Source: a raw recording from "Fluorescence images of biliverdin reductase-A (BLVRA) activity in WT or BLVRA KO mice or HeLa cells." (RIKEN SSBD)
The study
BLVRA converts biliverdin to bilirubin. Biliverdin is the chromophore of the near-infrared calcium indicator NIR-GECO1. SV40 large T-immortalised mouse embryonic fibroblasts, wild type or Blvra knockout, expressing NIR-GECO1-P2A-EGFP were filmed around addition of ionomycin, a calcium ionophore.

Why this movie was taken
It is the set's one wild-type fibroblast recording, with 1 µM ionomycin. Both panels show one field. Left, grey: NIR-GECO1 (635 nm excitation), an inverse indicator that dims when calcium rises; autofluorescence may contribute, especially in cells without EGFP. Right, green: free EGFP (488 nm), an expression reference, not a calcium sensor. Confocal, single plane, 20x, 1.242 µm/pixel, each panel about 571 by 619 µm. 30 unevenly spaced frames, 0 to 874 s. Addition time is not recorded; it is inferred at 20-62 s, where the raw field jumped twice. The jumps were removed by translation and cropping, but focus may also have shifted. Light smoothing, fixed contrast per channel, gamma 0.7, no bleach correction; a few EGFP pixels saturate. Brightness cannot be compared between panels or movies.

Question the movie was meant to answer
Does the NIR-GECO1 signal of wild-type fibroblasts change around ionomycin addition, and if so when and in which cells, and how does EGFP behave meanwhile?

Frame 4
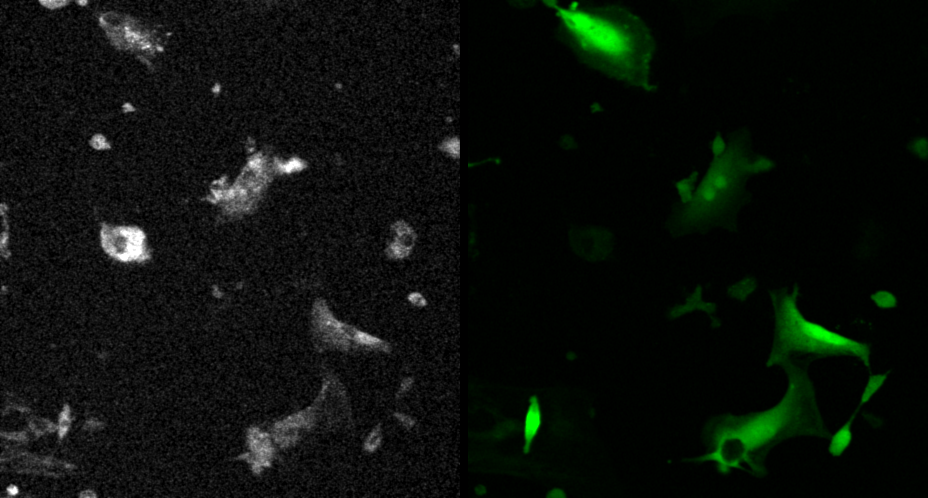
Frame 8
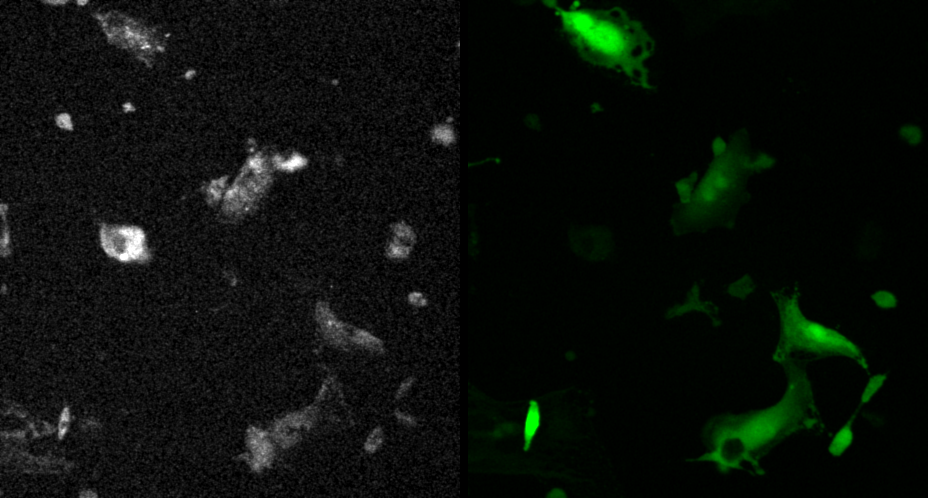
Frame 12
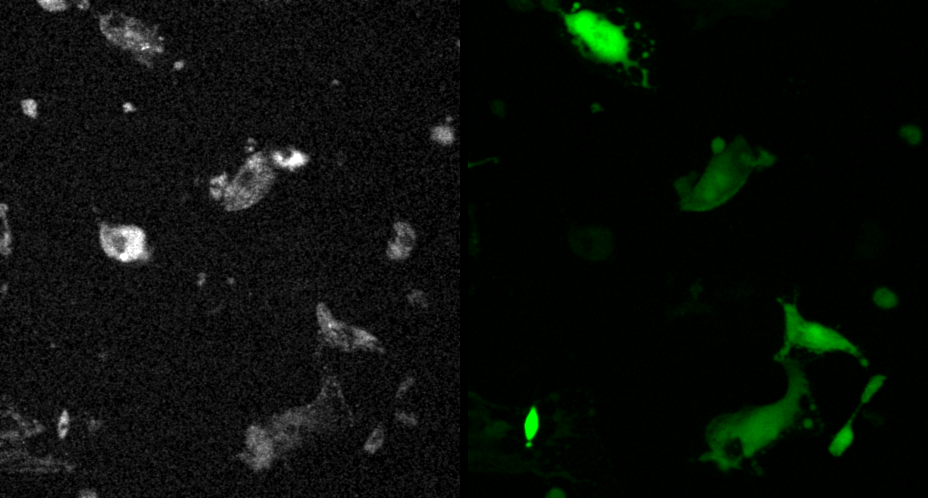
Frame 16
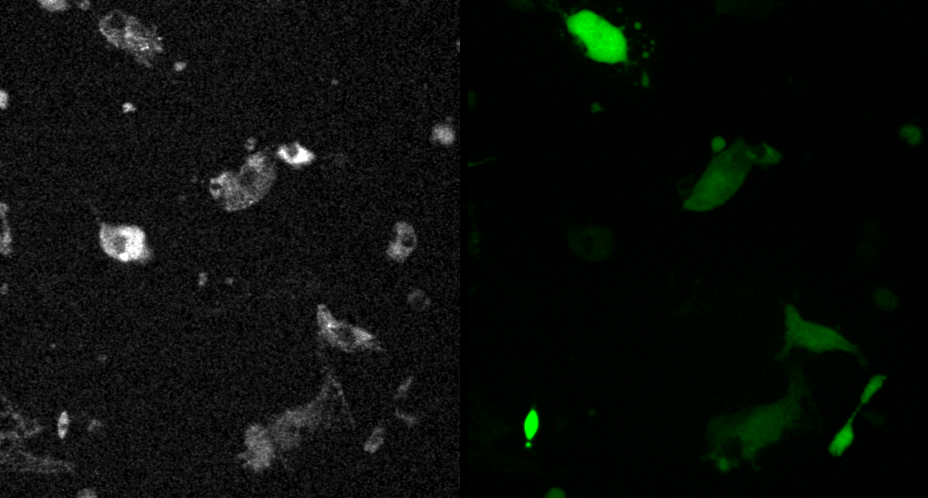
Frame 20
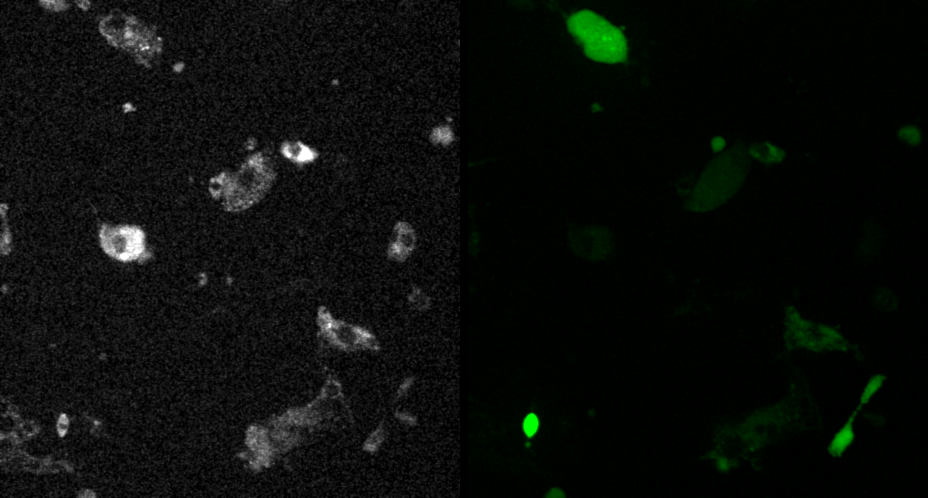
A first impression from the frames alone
Holes open behind an intact rim, then the lace breaks into beads. Seen: rounded EGFP-free gaps appear inside the flat margin while a thin line still marks the old outer edge. The margin becomes lace, then separate beads, and a smooth cell body is left behind. Ordinary retraction would pull the edge inward. Inference: the thin sheet may be dewetting, with holes nucleating behind an adherent rim and the remaining tubes pearling, or swollen vacuoles may be displacing cytosol. In other cells, toxin-opened tunnels and pearling of membrane tubes are known to follow changes in cortical tension. The notes mention gaps and beads but do not tell holes from vacuoles or explain why the rim survives.

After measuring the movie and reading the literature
Cell margin opens into holes, then beads
In one of four spread mouse fibroblasts filmed around the inferred addition of a calcium-raising drug, round gaps opened inside the thin margin while parts of the outer edge stayed in place, and the remaining strands broke into beads.

What decides between a hole and a vacuole could not be tested here: there is no membrane dye, marker in the medium, z-stack or vehicle control. What follows is one clear event, seen in full in 1 of 4 spread EGFP cells.

The cell at the top of the field has a broad flat margin, continuous until 82 s. From 104 s round gaps open inside it, and the main one widens from 5 to 15 um by 167 s, possibly by merging. Parts of the outer edge stay where they were: at 124 s 14 of 29 rays lie within 2 um of the earlier edge, but only 7 of 29 at 201 s, when the median edge has come in by 6.2 um. Meanwhile the cell body withdraws further; behind the top gap it goes from 28.3 to 17.7 um while the edge moves 2 um. By 353 s 12 separate beads remain on the right, 9 of them 3.5-9 um inside the old edge. EGFP in the crop is conserved from 104 to 353 s, so cytosol is redistributed. Focus, drift or display would not give growing gaps beside unmoved strands.

I think real holes in a partly held sheet are the likeliest reading, at about 50%. For it, 4 of 8 gaps fall close to background and the edge hardly bulges outward. Against it, the other 4 do not by 201 s, and the old footprint stays brighter than outside pixels equally far from the body, so scattered light is not the answer. A drained sheet that keeps its membranes (30%) and vacuoles (15%) remain. The lower cell seemed to help, with a gap darker than the faint lamella around it, but that place was already the dimmest before treatment.

The four cells differ: one full case, one partial, one ambiguous, and one middle cell that folds back a continuous edge. NIR-GECO1 dims in the middle cell too, so a calcium rise alone would not explain gaps. Ionomycin as the cause is inferred, addition time is not recorded, and no second movie exists.

The source paper, PMC10511041, uses ionomycin to compare indicator brightness and discusses no shape change in the passages read. The nearest paper opened, PMC5490010, describes toxin-triggered tunnels in endothelium as cellular dewetting; an ionomycin study in endothelium describes blebs and vesicles instead. Ten searches found no ionophore-induced margin holes, though older literature may hold them. What is left as new is the same kind of picture in one fibroblast. A membrane dye with fluorescent dextran in the medium would decide it.

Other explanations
(1) Cytosol drained from a sheet whose membranes remain and flatten, or a mixture of holes and drained sheet: about 30%. For: footprint excess over matched exterior, faint lamella outline after EGFP loss in the lower cell, incomplete floors. Against: 4 of 8 floors near background; membrane without cytosol may be invisible here, so this cannot be excluded.
(2) Swollen vacuoles displacing cytosol: about 15%. For: round smooth gaps; free EGFP cannot show a vacuole membrane. Against: no general outward bulge, gaps confined to the flat margin and outlasting the breaking of their outer strands. Frames are 20-41 s apart, so a brief collapse could be missed.
(3) Focus change: about 3%. Sharp strands remain beside gaps.
(4) Bleaching, leakage, display: about 1% for the gaps. Smoothing and 1.24 um pixels affect sizes and floors.
Remaining about 1%: other.

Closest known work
Nearest opened: PMC5490010 (passages). Toxin-triggered tunnels in endothelial cells, termed cellular dewetting, limited to about 10 um by an actomyosin cable. Same: holes growing in thin spread cells. Differs: cell type, trigger, proven tunnels, limited size. Left as new: a similar-looking margin opening and beading in 1 of 4 fibroblasts around inferred ionomycin addition.
PMC10959525 (passages): tunnels of 10-20 um after RhoA-inhibiting toxins; same likeness and limits.
PMC12338662 (preprint, passages): 10 uM ionomycin in endothelium gave vesicles, filopodia, blebs and loss of membrane integrity; retraction leaving fibres was given for histones. No lamellar holes in the passages read.
Abstract or opening only, not opened: PMC11548655 (calcium-dependent RhoA/ROCK activation), PMC3918691 (ionomycin, actin disruption, microparticles), PMC9950420 (migrasomes on retraction fibres), PMC8371123 (TMEM16F membrane expansion).

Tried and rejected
Gap counts depend on threshold: at 60 units dim patches before treatment counted as gaps. The automatic count in a check gives 4-5 small gaps in the middle cell at 104-145 s and one at 62 s, gone by 167 s; the images show no gaps there, so I treat them as dim-margin noise, and the count is not used. In the lower large cell it includes a dark object already present at 0 s.
The first draft said the rim was mostly stationary and gap floors reached background in general; a check narrows both. It also put the residual footprint down to scattered light; the matched-distance control went against that. The lower-cell hole test is no longer used as support for a membrane-free hole.
A pearling law was not tested: too few pixels. No significance is claimed from overlapping discs or smoothed pixels.
Raw data handling: single plane, no projection or averaging in time for the main result. Translation, cropping, 0.7 px smoothing, gamma (inverted assuming 0.7) and saturation can change sizes and levels but could not make gaps that grow over several frames beside fixed strands. Frame spacing may hide fast breaks or mergers.

